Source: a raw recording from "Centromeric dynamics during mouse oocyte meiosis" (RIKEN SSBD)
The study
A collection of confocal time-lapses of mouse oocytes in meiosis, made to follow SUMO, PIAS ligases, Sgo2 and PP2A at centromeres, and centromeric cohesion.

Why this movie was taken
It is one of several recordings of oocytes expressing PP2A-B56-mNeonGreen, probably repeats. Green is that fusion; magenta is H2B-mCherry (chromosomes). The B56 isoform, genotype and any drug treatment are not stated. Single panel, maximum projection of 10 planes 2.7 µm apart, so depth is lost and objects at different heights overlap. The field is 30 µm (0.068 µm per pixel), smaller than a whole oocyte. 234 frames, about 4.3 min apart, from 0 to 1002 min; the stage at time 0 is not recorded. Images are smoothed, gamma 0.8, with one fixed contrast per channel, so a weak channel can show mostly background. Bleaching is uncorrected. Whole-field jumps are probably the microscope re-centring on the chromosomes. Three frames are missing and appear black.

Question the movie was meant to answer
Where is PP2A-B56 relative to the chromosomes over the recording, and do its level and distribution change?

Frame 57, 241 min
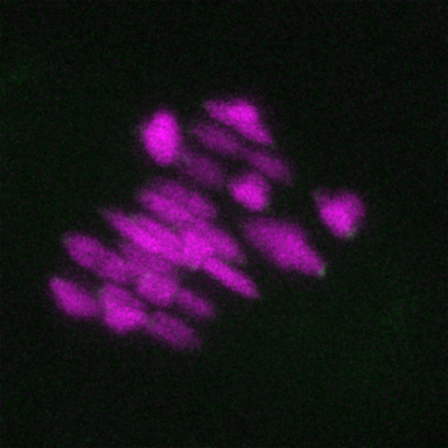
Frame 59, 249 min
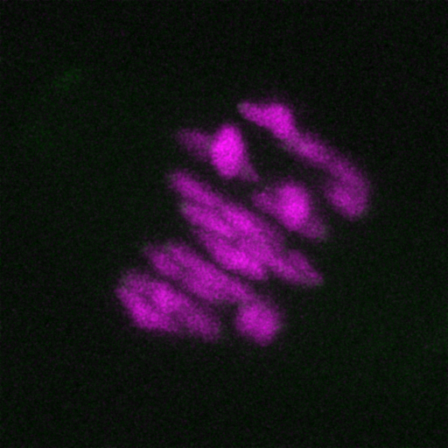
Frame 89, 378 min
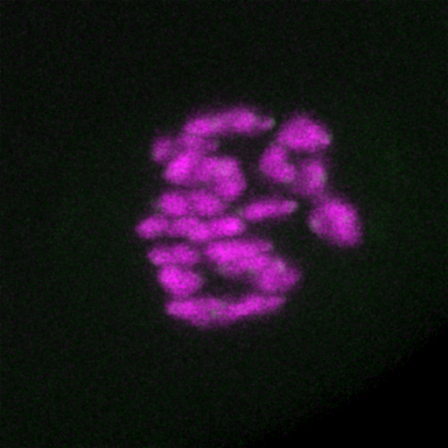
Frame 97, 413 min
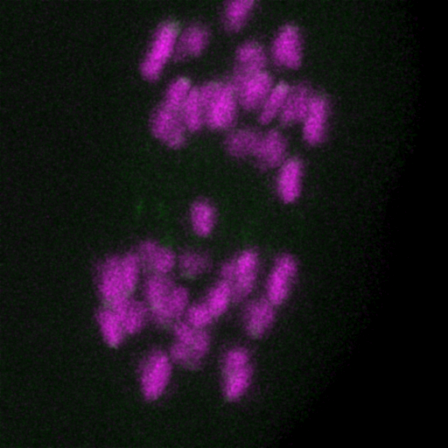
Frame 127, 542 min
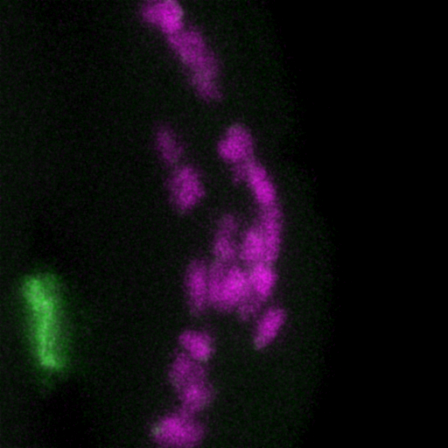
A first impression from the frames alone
PP2A-B56 leaves the chromosomes at anaphase I and appears in the midzone as dozens of separate foci that merge into one body. Frames: the chromosomal fusion signal peaks at 400-404 min and halves by 413 min. Faint midzone patches are present at 413 min. By 426 min dozens of foci of about 1 µm are scattered across the midzone, and by 434 min they form one oval. The midzone then holds the strongest PP2A-B56 pool of the recording. Knowledge: the phosphatase is usually discussed as a centromeric cohesin protector, and KIF4A is a reported anaphase partner (cited in the notes). Inference: the foci are probably separate bundles of overlapping microtubules that cluster as the furrow closes, and some of the protein may come from the chromosomes. Loss from the chromosomes and gain in the midzone could also be independent exchanges with the cytoplasm.

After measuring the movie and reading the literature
Cell-division enzyme gathers between separating egg chromosomes
In four of four recorded mouse egg cells, as the chromosomes first separated, a tagged enzyme became weaker on them, though not absent, and built up midway between the two sets: as dozens of separate spots in three cells and a beaded band in the fourth, before ending as one bright body.

What cannot be tested here comes first: there is no microtubule marker, photoconversion or endogenous stain, so the foci's identity, the recruiter and the source of the protein are inferences.

PP2A-B56 is best known for protecting centromeric cohesin. In 4 of 4 mouse oocytes, probably from one experiment, the tagged subunit weakened on chromosomes at anaphase I and built up between the separating sets. In L7 the raw chromosomal signal halved by frame 97, but the histone signal also fell by a quarter as chromosomes spread. Corrected by that ratio the loss was a third then and half by frame 100; across the four movies it was 35-53%. The protein is reduced, not gone.

The midzone integral was near zero before anaphase in every movie. In L7, 42-46 prominent foci about 1 µm wide appeared at frames 99-100, and one oval remained at frame 102. Separate foci were also seen in L14 and L3; L4, viewed edge-on, showed a beaded band. The long axis narrowed from 15-18 to 8-9 µm in the three movies where it could be followed. This fits a central spindle becoming a midbody.

Projected midzone signal exceeded the whole earlier chromosomal signal in 4 of 4, so transfer from chromosomes is unlikely to be the main source. Cytoplasm is the likelier supply, but no cytoplasmic fall was seen and rising expression is possible. Maximum projection could not create the foci or the compact body, but it can hide overlapping foci, alter apparent area as the plate tilts, and undercount chromosomes stacked in depth, so the budget is approximate. Clipping affects only the later body.

Several measurements went against stronger readings. Loss preceded visible midzone signal in only 2 of 4. Foci counts cannot separate fusion from packing: candidates stay level in L7, while prominent ones fall in L7, L14 and L4. The whole-frame detector failed in L3 and L4, and red is slightly raised at green foci.

The nearest paper opened is PMC7787666, showing B56 on the central spindle in C. elegans oocyte anaphase I. Human work links B56 to KIF4A there, B56 leaves RepoMan in anaphase, and midzone bundles compact. What remains new is a mouse example with separate foci. The source paper, apparently Ding et al. 2018, was not readable, and the mouse midzone literature was only partly searched. A robust but largely expected relocation.

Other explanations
1) Transfer of chromosomal molecules as the main source: about 0.15. Against: midzone exceeds the whole chromosomal integral, 4 of 4. For: the two changes fall within two frames and projection weakens the budget. A minor contribution is not excluded. 2) Overexpression aggregates: about 0.08. Against: equatorial only, at anaphase I, 4 of 4. For: expression unknown, no endogenous stain. 3) Display or bleed-through artefact: about 0.02. Against: L7 peaks 9.5-12.6 against noise sd 1.1-1.2, and present before clipping begins. For: red at the green peaks is raised, 10-12 vs 4.4-4.6 cytoplasm in L7 and 15 vs 1.9 in L14 frame 92; this could be slight crosstalk or chromosome halo and stays far below chromosomal red (about 80-100). 4) Chromosomal fall purely from projection: about 0.1. For: red also falls 23-27% at separation in 4 of 4. Against: green/red still falls 35-53% in 4 of 4. 5) One remnant per bivalent: about 0.03. Against: 42-46 prominent foci in L7 and no matching bright H2B.

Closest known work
Nearest opened: PMC7787666 (C. elegans oocytes). Tagged PP2A scaffold and both B56 subunits occupy the central spindle in anaphase I; one is then exclusively there, the other also on chromosomes. Same protein, stage and relocation; differs in species, holocentric chromosomes and BUB-1 dependence. Left as new: the mouse case, its separate foci (3 of 4 movies) and the size of the pool. Others opened: PMC7108865, KIF4A binds B56 or condensin, not both; PMC12357305, review, B56 redirected to KIF4A in anaphase; PMC4703885, B56 binding to RepoMan falls in anaphase; PMC8500333, compaction of human midzone bundles; PMC5268449, Kif4 in mouse oocytes, no B56 data in the passages found; PMC7072534, mouse oocyte B56 review, no midzone pool in the passages found. PMC12436617 notes Aurora B/C at the midzone. Not opened: PMC4274259 (Bastos 2014, human KIF4A and PP2A-B56 at the anaphase central spindle; unavailable; title). The last search, on mouse oocyte midzones, was refused, so that literature is under-searched.

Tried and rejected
My earlier claims withdrawn on checking: chromosomal loss leading in 3 of 4 (by green/red it leads in 2 of 4); packing preferred over merging (the prominent counts go against it); separate spots in all four (three, plus a beaded band). Raw halving of chromosome signal: replaced by green/red. Chromosome totals after frame 101 in L7: rejected, the mask takes in the bright midzone body. Whole-frame peak counts in L3 and L4: fail on noise. Spot count as a centromere measure: rejected, 62-310 peaks, mostly noise, so whether centromeric or arm signal falls is not known. Intensity between movies: not compared, contrast is set per movie. Cytoplasmic depletion: background stays about 12-13 in L7, uninformative because most of the cell is outside the field. Hull area in L14 does not shrink steadily (64, 49, 56, 62, 41 µm2), as expected if the plate also tilts; long axis used instead.

